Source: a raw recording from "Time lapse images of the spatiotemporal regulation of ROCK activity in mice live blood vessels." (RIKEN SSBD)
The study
Subcutaneous arterioles of living mice were imaged by two-photon microscopy before and after focal laser ablation. Across the collection, mice expressed FRET biosensors for ROCK, ERK or PKA, or a calcium sensor in smooth muscle; some received fasudil, hexamethonium, atropine or PBS.

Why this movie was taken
It is one of several recordings in the atropine group (muscarinic receptor blocker, presumably given beforehand; dose unknown), alongside control and hexamethonium recordings. The file name says "Duration" without explaining it. Grey is the sum of two near-identical emission channels, probably a widely expressed FRET biosensor; it shows structure, not enzyme activity, and is not specific to smooth muscle. One optical plane, 186 x 74 µm, 0.290 µm/pixel; 107 frames, 1.26 s apart, 0 to 134 s. Frames 1-25 are baseline; 26-32 are black, with no images. Ablation is inferred to fall in this pause, at an unrecorded moment; imaging resumes at frame 33 (41 s). The saved target, presumably the ablation site, is 43% across and 40% down. Frames average two raw frames and are smoothed, with fixed contrast and no motion or focus correction, so shifts are possible. Oblique streaks in the lumen are probably moving blood cells.

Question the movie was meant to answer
With muscarinic receptors blocked, does the arteriole's structure or calibre change after focal laser ablation, and if so where and for how long?

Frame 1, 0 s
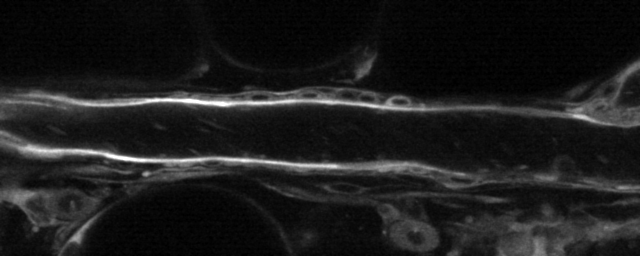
This is a subcutaneous arteriole cut lengthwise in a living mouse. Endothelium lines its lumen, and smooth muscle cells wrap around it, so their shortening narrows the vessel and restricts flow. In arterioles generally, calcium activates myosin light-chain kinase, while ROCK inhibits myosin phosphatase and helps sustain contraction. Sympathetic nerves also raise tone, whereas acetylcholine acting on endothelial muscarinic receptors usually relaxes the muscle through nitric oxide. Atropine blocks those receptors, so the coming injury tests whether muscarinic signalling shapes the size, spread or duration of any calibre change.

At baseline the arteriole is open, with a lumen about 17 µm wide in its middle stretch and no focal constriction. A smooth, continuous bright line bounds the lumen on both sides; it is probably endothelium and adjacent inner wall, perhaps with elastic lamina. Outside it, a row of small profiles with dark centres probably represents smooth muscle cells in cross-section, their nuclei excluding the sensor. The saved target lies on the wall beside this row. Faint oblique streaks in the lumen suggest that blood is flowing. Large dark, thin-rimmed neighbours are probably adipocytes. One image cannot establish resting tone or whether the calibre is steady.

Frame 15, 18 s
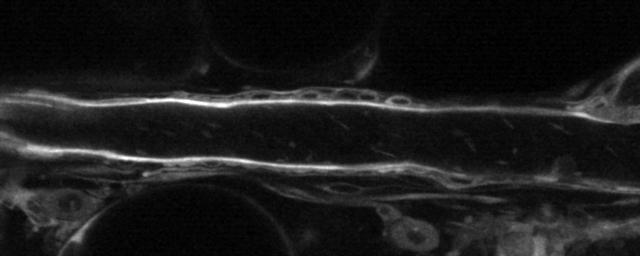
The arteriole holds a steady calibre through these 18 s. The lumen stays about 17 µm wide in its middle stretch, and the probable smooth muscle profiles beside the target keep their shape and spacing, with no local narrowing or travelling constriction. Smooth muscle is therefore not visibly shortening or relaxing, although steady width cannot distinguish balanced active tone from a mostly relaxed, pressure-distended wall. Slow vasomotion could also need a longer record to appear.

Blood is probably still flowing: lumen streaks change position and number between frames, as expected when cells move during the scan. They are probably labelled leukocytes or platelets among mostly dark red cells. By contrast, one faint rounded profile stays against the inner wall, well along the vessel from the target; it could be an adherent leukocyte or a bulging wall cell. Perivascular cells change slightly in outline without matching wall movement, so slight focus drift is likelier than a cellular response.

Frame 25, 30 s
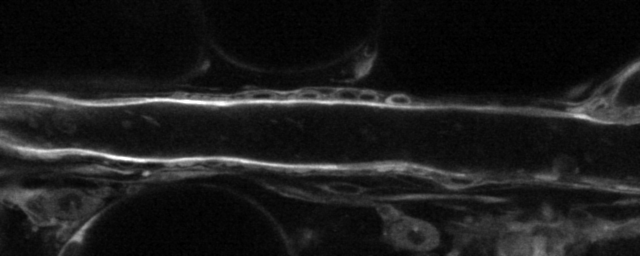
The arteriole ends its baseline as it began: smooth muscle shows no net shortening or relaxation, the middle lumen stays about 17-18 µm wide, and the row of probable muscle profiles beside the target keeps its spacing. About 30 s of constancy makes this a good reference, so a clear, local narrowing after the laser would be hard to dismiss as ongoing fast vasomotion; slower rhythms remain untested.

Blood cells still pass through. Their streaks change from frame to frame and become sparse and faint at 30 s, with a few rounder profiles near one end. Slower-moving cells could look rounder, but one frame cannot show that flow has slowed. The rounded profile on the inner wall stays put throughout, so it is attached or part of the wall, not passing cargo.

At that same end, an inner wall layer sharpens and fades again while the calibre holds, probably because slight tissue motion shifts the optical plane.

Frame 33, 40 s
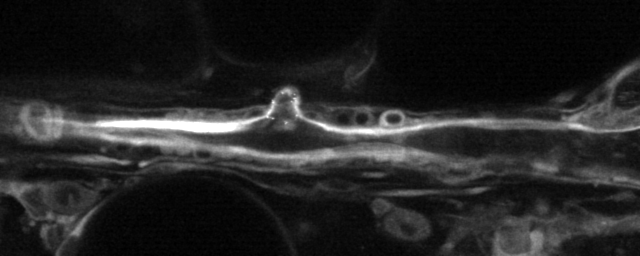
Smooth muscle has contracted strongly along the arteriole during the unimaged 10 s, so atropine, if it was effective, did not prevent an injury response. Both walls have moved inward by several micrometres, while the neighbouring adipocytes shifted by less than 2 µm. The lumen is now only a few micrometres wide, or nearly closed, on one side of the target, about 3-4 µm just past it on the other, and 9-11 µm farther along. Muscle profiles beside the wound have become rounder and thicker, as expected of shortening cells, and the inner lining looks thicker and brighter, probably because it is compacted.

At the target itself, the wall forms a small pouch studded with bright specks, probably damaged cell material. Its tip lies only about 3 µm outside the old position of the lining, close to the old outer edge of the muscle, so most of its height comes from the flanks contracting away from a wounded segment that stayed behind. Muscle there is probably killed or detached, so it cannot contract, and pressure adds a modest outward bulge.

Leaked ATP, calcium entry and spread between coupled cells could trigger this, with ROCK helping sustain it; none is measured here. Onset and direction of spread were missed, and flow streaks are no longer clear in the narrowed stretch.

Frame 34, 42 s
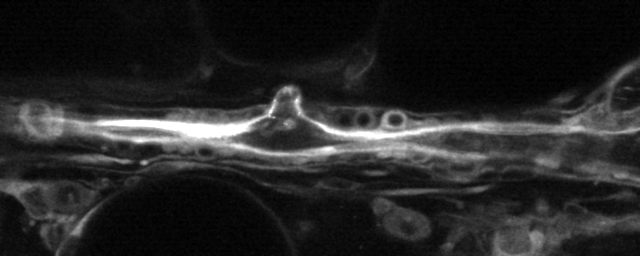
Smooth muscle is still shortening when imaging resumes, so the constriction had not reached its plateau during the pause. In about 1.3 s the narrow stretch just past the target goes from a few micrometres to nearly closed, and farther along the lumen shrinks from about 9 to 6 µm. Just past the target the wall opposite the injured side moves in about twice as far as the injured wall; farther along both walls close by similar amounts, about 1 µm each. Neighbouring adipocytes and a perivascular cell beneath stay in place, so the tissue is not simply sliding. Small rounded profiles now stand out behind the opposite wall, probably muscle cells thickening as they shorten, although a slight change of plane could also reveal them.

The wounded segment remains open as a short spindle between tight flanks, with its pouch intact, supporting local loss of contractile muscle there. Specks lie just inside it, perhaps debris or early platelets. The narrowed lumen has turned greyer, from infolded lining or slowed blood cells; flow has probably dropped sharply, but one plane cannot prove complete closure.

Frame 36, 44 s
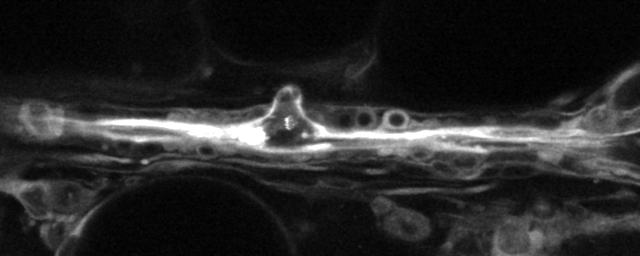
Smooth muscle keeps shortening, and the constriction now reaches well along the arteriole from the wound. Over about 2.5 s the farther lumen narrows from roughly 5-6 µm to a slit of 1-3 µm, mostly in the first half. On the injured side the inner lining moves in by up to 4 µm while the outer edge of the wall barely shifts, so the wall thickens as expected when circumferential cells shorten. On the opposite side the whole wall is drawn in, its outer edge by less than 1 µm nearer the wound and by 1.5-2 µm farther along. Near closure at increasing distance suggests a spreading or delayed response, perhaps through coupled muscle cells, although a uniform contraction would also close the widest stretch last.

The wounded segment shortens from a spindle about 25 µm long to a pocket about 15 µm long, because a dense, blunt mass fills one tapered end. This is probably lining folded and squeezed together, though early platelet accumulation is possible. The pouch keeps its height, supporting lost contractility there. Specks gather more conspicuously inside the pocket, probably debris or blood cells trapped where flow has nearly stopped; one plane cannot prove a seal.

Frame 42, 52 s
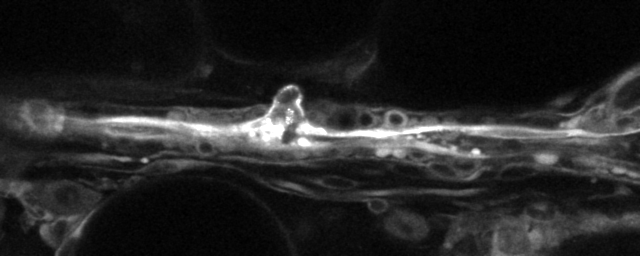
The wounded segment, the last open stretch, is now almost plugged. A dense mass advances about 5 µm from one constricted flank, mostly by 47-48 s, then nearly stops. A smaller lobe grows inward from the other flank, leaving a gap about 4 µm wide at the level of the original lumen. The pouch keeps its height but narrows at its neck, so it still shows no sign of contracting like the flanks.

The mass becomes lumpy as it fills the pocket. Muscle squeezing could be pushing folded lining and damaged cells into the non-contracting gap, but platelets collecting on the injured wall would also fit; without a platelet marker, these remain open.

Farther along, the vessel stays shut until about 50 s, with bright specks between its linings from about 49 s. By 52 s those linings part, and the lumen 50-60 µm from the wound goes from 2-3 to about 5 µm. The outer wall there moves out by about 1 µm while the tissue beyond it keeps its place, so muscle in this stretch has probably begun to lose force, although slight blurring of nearby cells leaves room for some focus change. The specks stay put and are probably trapped blood cells or debris.

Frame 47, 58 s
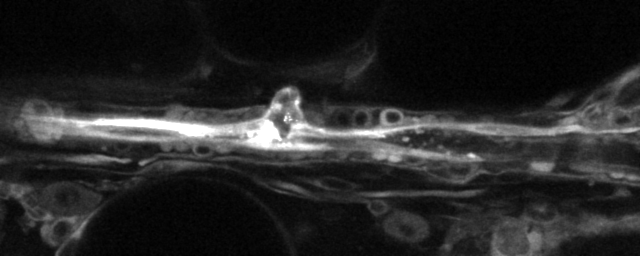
The distal stretch of arteriole, meaning the longer imaged stretch leading away from the wound, continues to reopen, while the part beside the wound stays shut. Its lumen widens steadily as a wedge tapering toward the injury: from about 2 to 6 µm some 45 µm from the wound, while near the far end the linings move from about 8 to 10-12 µm apart. The outer wall moves outward by 1-1.5 µm, while perivascular cells farther out barely move, so this is real widening rather than a focus shift, though some plane change may contribute. Muscle there is probably losing force first, letting pressure from a still-open part of the vessel push the walls apart; active relaxation and passive yielding look alike here.

The specks in this lumen keep nearly the same places for 6 s, so they are probably blood cells, platelets or debris in stagnant fluid: reopening has not visibly restored flow.

At the wound, the dense mass becomes more solid and closes across the pouch's base, leaving a small cavity mainly within the pouch. This fits folded, compacted wall or a growing platelet plug. On the opposite flank the lining brightens without clear reopening.

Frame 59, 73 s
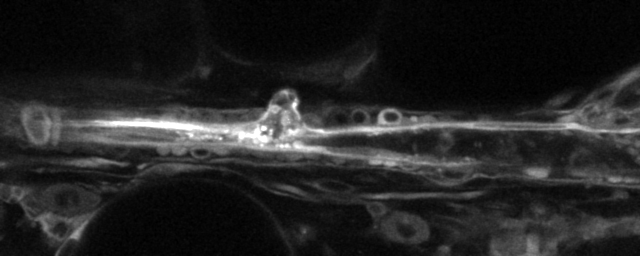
Smooth muscle continues to lose net force away from the wound, and the reopening now extends back toward the injury. Midway along the distal stretch the lumen widens gradually from about 6 to 8-9 µm, and toward the far end it reaches about 11 µm, still well below baseline; the tip of its open wedge advances roughly 15 µm toward the wound. The wall opposite the injured side does most of the moving nearer the wound, while a perivascular strand beyond it stays put, supporting real relaxation or yielding to pressure.

The specks trapped there disperse from about 63 s, and larger, hazy profiles occupy the lumen by 71-73 s. Blood is probably moving in or mixing from the open end, but through-flow is not shown.

At the wound, the dense mass breaks into granules from about 68 s, and grey, grainy material fills much of the pouch. The opposite flank loosens into separate lines with specks between them. Compressed lining may be unfolding, or platelets and debris shifting, but perivascular cells there also change outline, so a focus shift could contribute. The vessel beside the wound remains obstructed.

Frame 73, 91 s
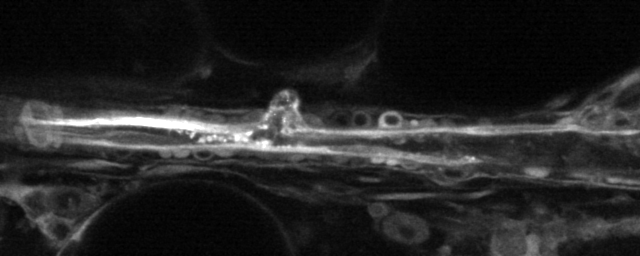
Smooth muscle midway along the distal stretch starts to regain net force. The lumen there peaks at 8-9 µm around 76 s, then narrows to about 6 µm by 91 s, while the far end stays open at about 11 µm. A narrowing confined to one part, while its open end keeps its width, suggests renewed local contraction more than a general fall in pressure, though a small plane shift at 91 s may exaggerate the last step. Between about 85 and 90 s a thin channel seems to reach the injured segment. Small specks and short streaks change position in the distal lumen, so blood is at least mixing there; through-flow is still not shown.

At the wound, the dense mass at the pouch's base thins from about 80 s. Bright granules become more prominent in the opposite flank, and a dark gap appears where the mass had been. Debris or loose platelets may be shifting that way, but unfolding lining would also fit.

In that flank, the lining parts into two clearer lines, and the lumen between them widens from about 4 to 5 µm, most visibly from 89 to 91 s. Muscle is probably starting to yield there, but the large profile at the vessel's end and nearby cells change outline too, so a plane shift may exaggerate the opening.

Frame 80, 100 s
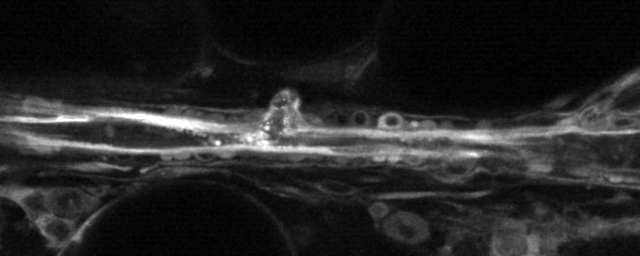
The arteriole's two sides now move in opposite directions. In the flank beyond the wound, the lumen widens step by step through the interval, from about 5-6 to 8 µm in its middle and from 4 to 6 µm nearer the vessel's end. The sharpest change comes at 94-96 s, when the large profile straddling that end parts into two halves, so it is probably wall, and the end becomes a clear channel. Nearby perivascular cells barely change, which favours real opening. Muscle is probably losing force while blood pressure pushes the folded lining apart.

In the same step, the flank's bright granules shift toward the wound and grainy material refills the gap at the pouch's base, as if pushed from this side. A rounded profile, probably a blood cell, stays nearly still in the new channel, so through-flow is not restored.

The distal stretch keeps narrowing, from about 6 to 3 µm midway and, at 99-100 s, from about 9 to 5 µm farther along, where fine lines of lining now cross the lumen. Perivascular cells beneath it hold their positions and sharpness, so this is probably a second constriction advancing toward the far end rather than a shift of plane.

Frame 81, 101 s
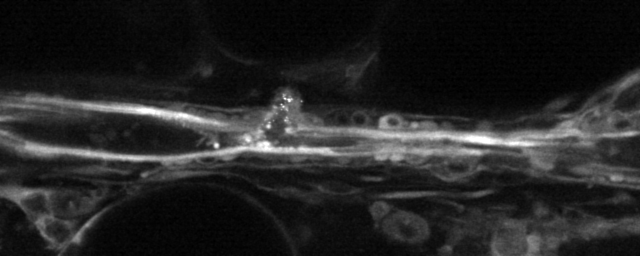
The flank that had been opening step by step now springs wide. Its lumen goes within 1.3 s from about 6-8 to 11-12 µm. Both walls move outward while the adipocyte edge beneath hardly moves. Near the vessel's end, an inner layer that stood away from the wall now lies almost against it, and muscle bumps under the lower wall flatten, as expected when lining unfolds and muscle is stretched. Smooth muscle relaxes too slowly to explain this alone; blood pressure is probably distending an already weakened wall. Some perivascular strands blur, so a plane shift may exaggerate it.

The single stalled profile gives way to several faint ones, so blood is probably entering, though the channel still tapers shut at the wound. A bright round body stays beside the lining near that tip. Granules at the wound thin out and stand separately through the pouch, perhaps pushed in.

In the same step the second constriction moves farther along the distal stretch, where the linings meet over most of its length and only the far end stays open, at about 5-8 µm. Tissue beneath does not shift, so the narrowing is probably real. It could be muscle contraction, loss of pressure on that side, or both.

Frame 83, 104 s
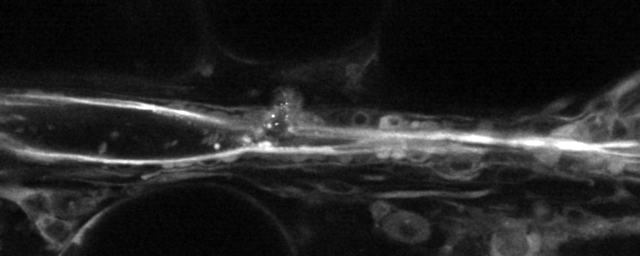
The second closure of the distal stretch is completed while the opposite flank keeps distending. The flank's lumen widens in slowing steps from about 12 to 15 µm, close to its baseline in the middle, a little above it toward the vessel's end and still below it nearer the wound. Its lining becomes thin and taut, as expected where muscle has lost force and pressure stretches the wall.

At the distal end, the lumen shrinks from roughly 5-8 to about 3 µm or less, and nearer the wound its linings press into one bright line. The inner lining moves inward farther than the outer wall, and muscle profiles bulge beneath it while a perivascular process just outside stays put. This wall thickening favours a second contraction, which has advanced from the middle of the stretch to its end. Released vasoconstrictors or renewed calcium entry could drive it, but passive collapse from lost pressure may contribute.

A few blood cells shift in the open flank, yet one stays nearly still from 102 s and granules remain at its tip, so the wound probably still blocks through-flow.

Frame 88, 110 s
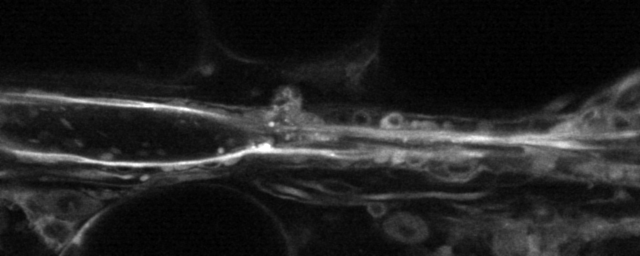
The second closure of the distal arteriole gives way abruptly. From 104 to 107 s the linings there stay pressed together, sealing even the vessel's end, so muscle is holding its force or lacks pressure to oppose it. The end parts slightly at 109 s, then within 1.3 s opens into a wedge about 5 µm wide. Both wall layers move outward, while a perivascular cell just beyond stays put, favouring real opening. As on the other side, this is too fast for muscle relaxation alone; pressure probably pops apart a wall that was already losing force.

Blood may be moving again in the other flank: streaks replace several round profiles there, and fine lines cross the pouch's base toward the distal lumen. The cell stalled since 102 s is not carried off, however; it settles against the lining at nearly the same place. The small specks in the pouch fade by 110 s, while a few bright granules remain at its base, so partial washout or a plane shift would both fit. That flank is about 16 µm wide, now wider than its own baseline away from the wound. Through-flow is not proven.

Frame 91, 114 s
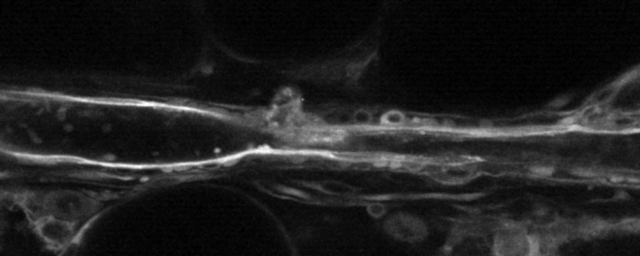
The distal arteriole completes its second reopening in one abrupt step, then holds. Between 110 and 111 s its lumen widens to about 10 µm near the vessel's end and 5-6 µm midway to the wound, with little change by 114 s. The inner lining on the injured side moves out by 3-4 µm, and a bulky profile in the opposite wall flattens against it, as expected when smooth muscle yields and is stretched. Blood pressure probably separated linings around muscle already losing force. Perivascular cells keep their positions, though one loses sharpness, so a small plane change may contribute.

At the wound, the bright granules at the pouch's base give way at 111 s to fine strands, then smooth grey material, perhaps platelets or wall debris. The other flank is about 16 µm wide, which nearer the wound is still short of baseline but toward the vessel's end is several micrometres more than before injury; muscle there has lost its resting tone, or pressure is building in a segment whose outlet is blocked. Its moving streaks become rounder profiles, perhaps slowed cells. Both sides are open, yet the wound may still limit through-flow.

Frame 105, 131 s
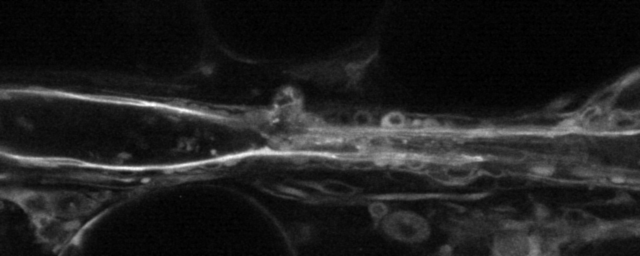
The distal calibre has largely settled, with no third contraction, while the flank that sprang open goes on widening slowly, from about 16.5 to 17.7 µm. It now exceeds its own baseline by about a quarter in its middle and by nearly half toward the vessel's end, with a taut lining, yet stays slightly narrower than baseline nearer the wound. Muscle that has lost its resting tone, or pressure held behind an obstruction, would both do this. The distal end holds around 10 µm, well below baseline, so recovery remains uneven.

The main restriction is now at the wound. A smooth mass of roughly 20 µm hangs from the injured wall into the distal lumen, leaving a slit of only about 2 µm along the opposite wall, clearest through 123 s. Its persistence between open segments makes folding by active constriction less likely and a platelet-rich plug more likely, though damaged wall could also contribute. By 129-131 s it loosens into grainy strands, and material appears across the adjoining lumen. That could be breakup, unfolding lining or new deposits, but nearby perivascular cells also sharpen, so a plane shift may contribute.

Short streaks keep changing places in the open flank until 125 s, then larger clusters appear by 129-131 s, probably blood cells or platelets gathering in slow flow. Blood still moves there, but through-flow remains unproven.

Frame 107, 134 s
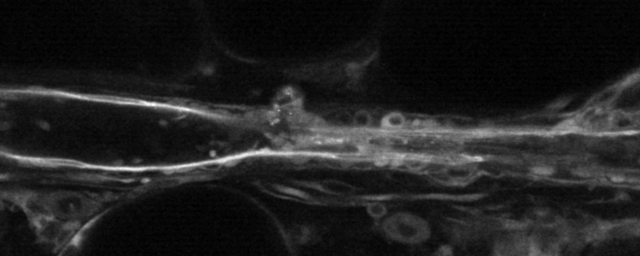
Smooth muscle holds the calibre reached earlier: the open flank stays at about 18 µm, wider than its own baseline of 12-14 µm toward the vessel's end, the distal end stays around 9-10 µm, and no new contraction starts before the recording ends. Blood in the open flank is barely moving. One faint profile, if it is the same cell, drifts about 5 µm toward the wound in 2.5 s, far slower than normal arteriolar flow. A bright round profile beside the lining has moved less than 2 µm since 101 s, so it is probably attached or trapped. The cluster seen at 131 s changes shape and largely fades, so it was not a stable aggregate.

Grainy material still fills the lumen beside the wound, with small strands projecting into the open flank. This fits a platelet-rich plug with damaged wall, and no clear channel crosses it.

Under atropine, then, injury still caused near-closure, with uneven reopening from about 52 to 111 s and a distal second narrowing that built from about 80 s and was complete around 102-109 s. Whether atropine altered that duration requires a set of control recordings and confirmation that the dose blocked the receptors.

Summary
An arteriole's calibre reflects a balance: circumferential smooth muscle pulls the wall inward and blood pressure pushes it out. Calcium typically triggers the contraction and ROCK helps sustain it, but neither was measured here. At baseline (0-30 s) the lumen was steady, about 17 µm wide in the middle and 12-14 µm toward one end. After the unimaged pause, muscle on both sides of the injury had contracted strongly, and narrowing continued from 41 to about 44 s. The injured segment stayed behind as a pouch between the flanks, bulging only slightly, probably because its muscle was damaged, then filled with dense material by 52-58 s. The distal stretch (direction of flow unknown) began to reopen at about 52 s and peaked near 76 s at 8-9 µm midway and 11 µm at its far end. It then narrowed again from the middle outward, closing fully around 102-109 s, and reopened abruptly at 110-111 s. The opposite flank opened gradually from about 89 s, sprang wide at 101 s, and went on to exceed its own baseline away from the wound. By 134 s it was about 18 µm wide and the distal end 9-10 µm, with grainy material, perhaps a platelet-rich plug, obstructing the lumen beside the wound.

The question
The movie answers partly. Calibre and structure clearly change with atropine in the animal: compare the open vessel at 0 s with the near-closed flanks at 42 s. Constriction extends along most of the imaged vessel, while the wound forms a pouch. Duration differs by region. The flank opposite the distal stretch stays narrowed until 101 s, then regains or passes its baseline except near the wound. The distal stretch partly reopens by 73 s, narrows again from about 80 s, closes by 104 s and remains below baseline at 134 s, so its full duration exceeds the recording. Onset is missing, focus shifts blur small changes, and muscarinic blockade was not verified. For comparison, one control and one hexamethonium recording reopened away from the wound at about 60 s, and two other atropine recordings at about 80-110 s, with abrupt steps. That hints at longer constriction under atropine, but these are few vessels with different wounds, and a second control hardly closed.

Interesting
First, one flank sprang open within 1-3 s, and the distal stretch did so at 110-111 s. Muscle may lose force gradually until pressure separates folded lining. I am fairly confident that the opening is real, less so of the mechanism. Volumetric imaging with muscle calcium, ROCK activity and local pressure recorded together would test it.

Second, the distal stretch narrowed again while the other flank opened and then distended beyond baseline. This could be a second contraction from released vasoconstrictors or renewed calcium entry, or collapse as pressure fell. Its start in the middle while the far end stayed open, and the bulging muscle profiles, favour contraction, with moderate confidence. Calcium imaging, flow measurement and thromboxane or serotonin receptor blockers could separate these.

Third, the lumen beside the wound remained filled after its flanks reopened, and cells in the open flank barely moved. Obstruction may therefore outlast constriction, as a platelet plug or displaced wall. I am fairly confident of persistent obstruction in this plane, but not of its composition. Platelet and endothelial labels, a plasma dye and platelet depletion would test it.

